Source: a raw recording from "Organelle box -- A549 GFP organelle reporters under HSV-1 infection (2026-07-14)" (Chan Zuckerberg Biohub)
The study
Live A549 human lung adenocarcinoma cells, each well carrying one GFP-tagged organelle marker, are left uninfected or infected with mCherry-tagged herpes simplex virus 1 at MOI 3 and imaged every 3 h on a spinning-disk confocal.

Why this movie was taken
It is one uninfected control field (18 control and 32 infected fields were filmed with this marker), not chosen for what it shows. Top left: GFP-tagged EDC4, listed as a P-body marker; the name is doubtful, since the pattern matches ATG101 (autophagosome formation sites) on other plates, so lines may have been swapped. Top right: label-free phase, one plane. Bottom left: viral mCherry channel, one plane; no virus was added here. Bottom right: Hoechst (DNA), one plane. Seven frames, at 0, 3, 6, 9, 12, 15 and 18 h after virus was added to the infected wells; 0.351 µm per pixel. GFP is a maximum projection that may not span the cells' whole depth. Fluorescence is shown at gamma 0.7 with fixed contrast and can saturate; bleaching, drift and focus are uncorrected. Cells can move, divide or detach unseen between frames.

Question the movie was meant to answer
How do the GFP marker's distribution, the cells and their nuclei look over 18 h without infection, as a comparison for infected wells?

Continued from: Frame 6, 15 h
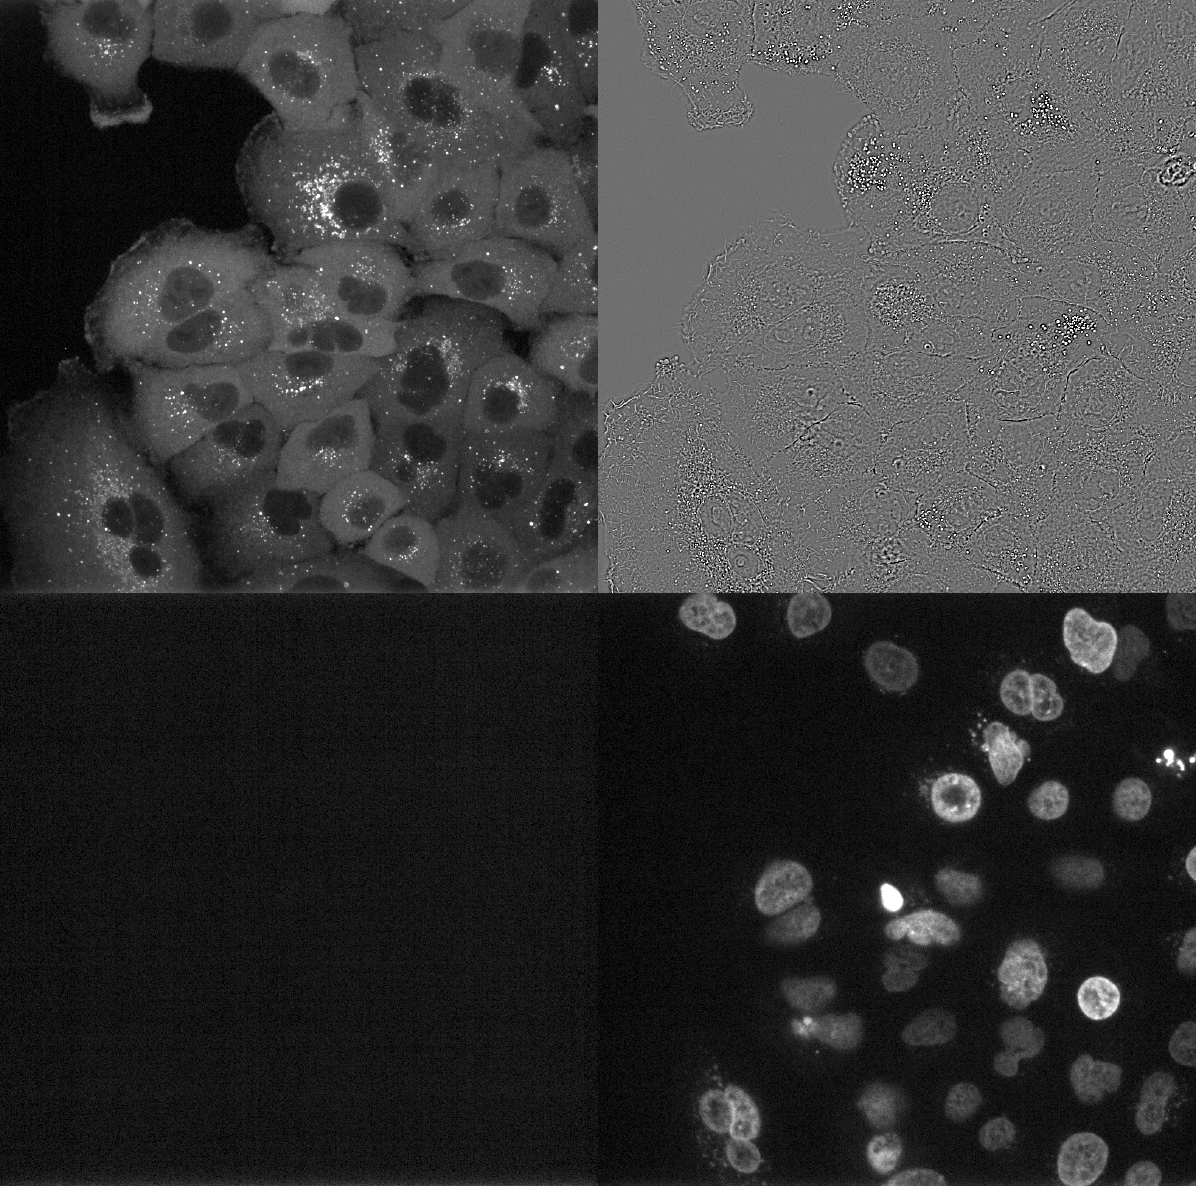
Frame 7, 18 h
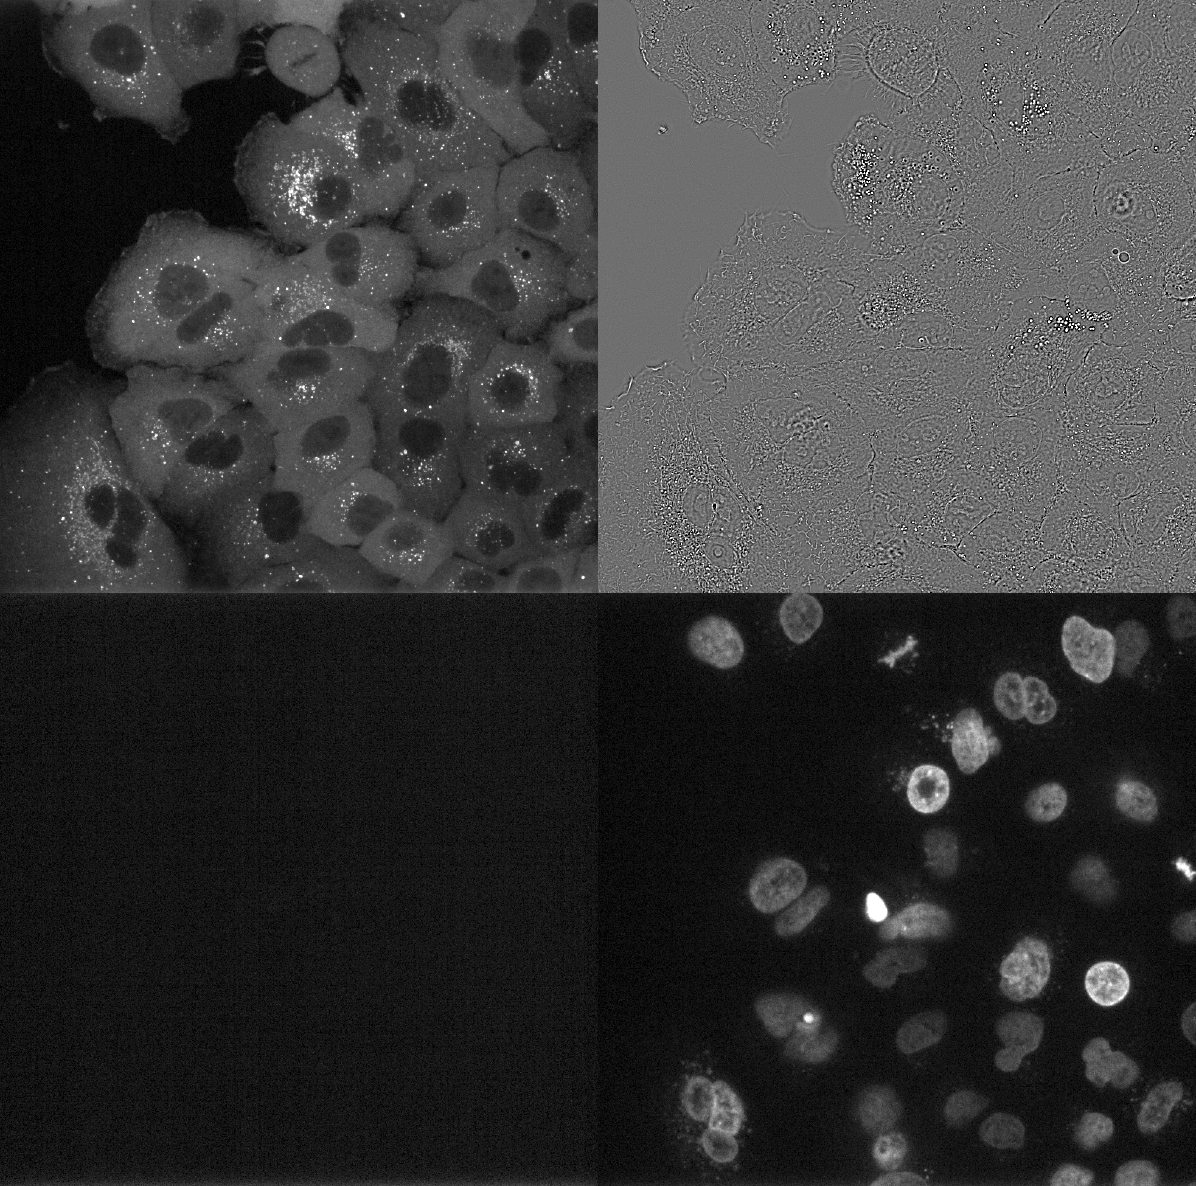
The island is still dividing at 18 h, and mitosis is now caught directly. A cell near the upper free edge, flat at 15 h, has rounded up with most chromosomes in a narrow plate and a few small DNA pieces off to one side, so it is in late prometaphase or near metaphase. Retraction fibres anchor it to where it had spread. Its bright perinuclear puncta cluster is gone, leaving nearly uniform cytosolic protein with a scatter of small, dim puncta, so assembly is probably suppressed in mitosis. In other human cells P-bodies disassemble in mitosis [PMC3534667] and autophagy initiation is repressed, with ATG13 puncta lost [PMC7138195], so the name stays open. Condensed chromatin in a rounded cell at the right border is probably a second mitosis; the visible part of that cell also lacks bright puncta.

The lower-interior pair has spread and its nuclei have enlarged, supporting recent division.

The right-hand apoptotic fragments are gone from their former place; a refractile body over a neighbouring nucleus, with hazy Hoechst, may be that corpse relocated. The left corpse keeps one small dense bead, and the other original corpse has faded to speckled DNA in its granular body; both fit digestion. Interphase cells retain cytosolic protein and variable puncta, and viral mCherry remains absent: division, death and migration all occur here without infection.

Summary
These A549 epithelial cells spread, migrate, divide and clear their dead while holding a tagged protein in both cytosol and puncta. From 0 to 6 h, the loose island pushed lamellae into open space, and an edge cell withdrew its tail, leaving probable retraction fibres. One cell by 6 h, two more by 9 h, two by 12 h and one or two by 15 h were each replaced by a pair with smaller nuclei, so division probably continued throughout. By 15 h, spreading and proliferation had closed most interior gaps; cells covered about 59% of the field at 0 h and 82% at 18 h. At 18 h, one rounded cell was near metaphase, and another probably was.

Two corpses with condensed DNA were present from the start; a third dense mass became clear at 6 h. A right-hand cell that had blebbed at 0 h and then recovered was probably the one dead with fragmented chromatin by 12 h. Both original corpses lost much of their dense DNA by 15–18 h, probably through digestion, although focus varied. The tagged protein stayed cytosolic and punctate in interphase cells, with puncta crowded near nuclei. Bright puncta per cell-covered area fell by about 45% from 0 to 3 h, partly recovered, then stayed roughly steady.

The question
This movie answers the question clearly but qualitatively for this field, and only partly as a general baseline. Without virus, the marker remains cytosolic, largely nucleus-excluded and punctate, with strong cell-to-cell differences (0, 9 and 18 h). Two other uninfected fields also lose about a third of their puncta density in the first 3 h, so 0 h alone is a misleading reference: infected wells should be compared time for time. Most cells stay flat and attached; the island becomes more crowded. Nuclei vary from oval to lobed or multiple, yet most remain intact. Sporadic death and mitosis occur, so condensed DNA, rounding or loss of puncta in one infected cell need not mean infection; nor need a single ring-like nucleus, although in one infected field inspected many nuclei showed DNA at their rims by 12 h and many cells rounded. Viral mCherry is absent throughout. The doubtful marker name, few fields, 3 h intervals, focus changes and incomplete projection prevent firm rates or puncta counts per cell.

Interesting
1. The upper mitotic cell at 18 h has lost its bright perinuclear cluster and keeps only small, dim puncta, while interphase neighbours keep theirs. Mitotic signalling may block assembly, as known for P-bodies [PMC3534667] and for autophagy initiation [PMC7138195]. Confidence is moderate: this is one complete cell plus a probable one cut by the border, and rounding may lift puncta out of the projection. Test with full-depth, minutes-apart imaging and co-staining for DCP1A (P-bodies) and FIP200 (autophagy initiation).

2. One upper edge cell keeps a ring-like nucleus and an exceptionally dense puncta cluster from 0 to 18 h, with nearby Hoechst specks clear from 3 h. The hole is poor in tagged protein as well as DNA at every time, which favours a large nucleolus over a cytoplasmic channel; the specks could be lysosomal dye or mitochondrial DNA. Persistence is certain, meaning uncertain. Test with nucleolin, lamin, LAMP1 and TFAM staining in three dimensions.

3. Corpses seem to be processed at different rates: the left one, carried 20–27 µm per interval up to 9 h, shrinks to a bead, whereas the teardrop mass stays dense from 9 to 18 h. Neighbours may engulf corpses but acidify them unequally. Engulfment is plausible, not shown. Test with pH-sensitive corpse labelling, membrane imaging and bafilomycin.

